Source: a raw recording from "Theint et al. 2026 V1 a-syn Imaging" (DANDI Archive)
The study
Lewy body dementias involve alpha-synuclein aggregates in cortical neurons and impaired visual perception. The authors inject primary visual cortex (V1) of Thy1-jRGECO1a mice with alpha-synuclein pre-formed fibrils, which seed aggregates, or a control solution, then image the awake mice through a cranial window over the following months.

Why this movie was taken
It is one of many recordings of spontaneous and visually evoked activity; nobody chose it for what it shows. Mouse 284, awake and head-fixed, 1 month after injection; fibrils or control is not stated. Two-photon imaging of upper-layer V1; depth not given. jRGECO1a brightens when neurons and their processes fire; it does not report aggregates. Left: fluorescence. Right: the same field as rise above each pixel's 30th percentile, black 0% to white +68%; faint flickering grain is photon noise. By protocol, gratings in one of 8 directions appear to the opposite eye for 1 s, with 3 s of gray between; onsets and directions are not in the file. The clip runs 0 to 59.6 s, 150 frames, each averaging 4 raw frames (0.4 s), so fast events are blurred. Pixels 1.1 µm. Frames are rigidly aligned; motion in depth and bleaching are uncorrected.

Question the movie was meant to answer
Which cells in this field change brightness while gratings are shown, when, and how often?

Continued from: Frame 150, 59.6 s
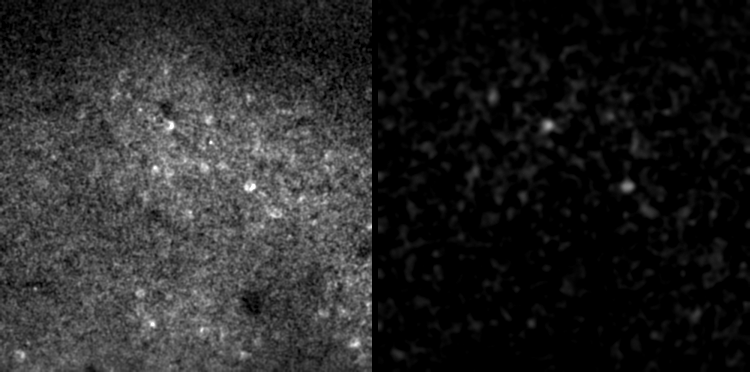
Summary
Upper-layer V1 acts here as a sparse network: mainly excitatory neurons fire in turn, each burst admitting calcium that brightens jRGECO1a and then clears within one or two frames. Three lower-right cells were raised at 0.0 s, but the active set soon changed and kept rotating. Some responses lasted longer, such as the cell left of centre at 16.4 to 17.2 s, probably through repeated spiking.

Beneath this turnover runs a 4 s rhythm matching the grating cycle. Averaged over cycles, the neuropil rises about 5% at 2.4 s and every 4 s after, most clearly at 2.4, 10.4, 14.4, 18.8, 22.4, 30.8 and 38.4 to 38.8 s. Extra rises, as at 5.6, 24.8, 28.4, 33.2 and 48.8 s, fall out of step and are probably spontaneous or arousal-linked. Near-silence separated many of them (4.4, 20.0, 32.4, 37.2 and 47.6 s). The rapid falls at 23.2, 31.2 and 39.2 s fit this mouse line's fast calcium signal (PMC6181368), although brief depth shifts probably enlarged some rises, especially at 22.4 and 38.4 s. No lasting change in network state was evident.

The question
Largely, for timing. The left cell of the lower-right pair brightens by 30 to 66% in 14 of 15 cycles, from about 2.4 s to 58.4 s, with only a faint response at 42.4 s. It is very probably grating-driven. About 22 of 197 active sources, with their surrounding neuropil subtracted, also follow the 4 s cycle, and none follow nearby periods. Two other grating recordings, one from this mouse, share the rhythm; two black-screen recordings, one from this mouse, lack it. If the protocol ran as stated, gratings probably began near 2 s and every 4 s after.

Most cells instead recur irregularly, such as the lower-left corner neuron, the central neuron and the cell beneath the small upper dark gap. Some may prefer one direction and so answer few gratings, but directions are missing, so tuned and spontaneous responses cannot be told apart. Depth shifts may add or hide events. No treatment effect can be inferred.

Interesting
1. The pair's left cell responds in nearly every cycle, while its neighbour is strong only in a few (22.4, 26.8, 38.8 s). It may answer most gratings whatever their direction, implying broad tuning. Conversely, a left-edge neuron tends to fire just before the shared response (9.2 to 10.0, 21.2 to 22.0, 29.2, 49.6 to 50.0 s), so gratings may suppress it. Confidence is high for the first rhythm, moderate for broad tuning and low for suppression. Stimulus onsets, directions and blank trials would test all three.

2. Strong somatic responses often occur without a neuropil rise (16.4, 45.6, 52.0 s), yet the neuropil keeps the grating rhythm that most somata do not. In mouse V1, neuropil patches answer gratings more reliably than neighbouring cells (PMC5519560), so neuropil here may pool broad input while somata report selective output. Confidence is moderate, since focus changes affect both. Pupil and running records, with a calcium-insensitive reference label, could separate these causes.

3. A tiny bright speck just above the field's centre is clear at 0.0, 10.0 and 59.6 s but dim at 10.4, 22.4, 38.4 and 50.8 s, without a matching transient. It could be lipofuscin or indicator stored in lysosomes, where jRGECO1a is known to collect (PMC4846379, PMC6181368); nothing identifies it as synuclein. It dims slightly more often when gratings are expected, so small stimulus-linked movements are possible, but the neuropil rhythm persists without its dimmest frames. Confidence is low for its identity and moderate that it marks focus change. Spectral imaging, a z-stack and later staining for lysosomes and phosphorylated synuclein could identify it.

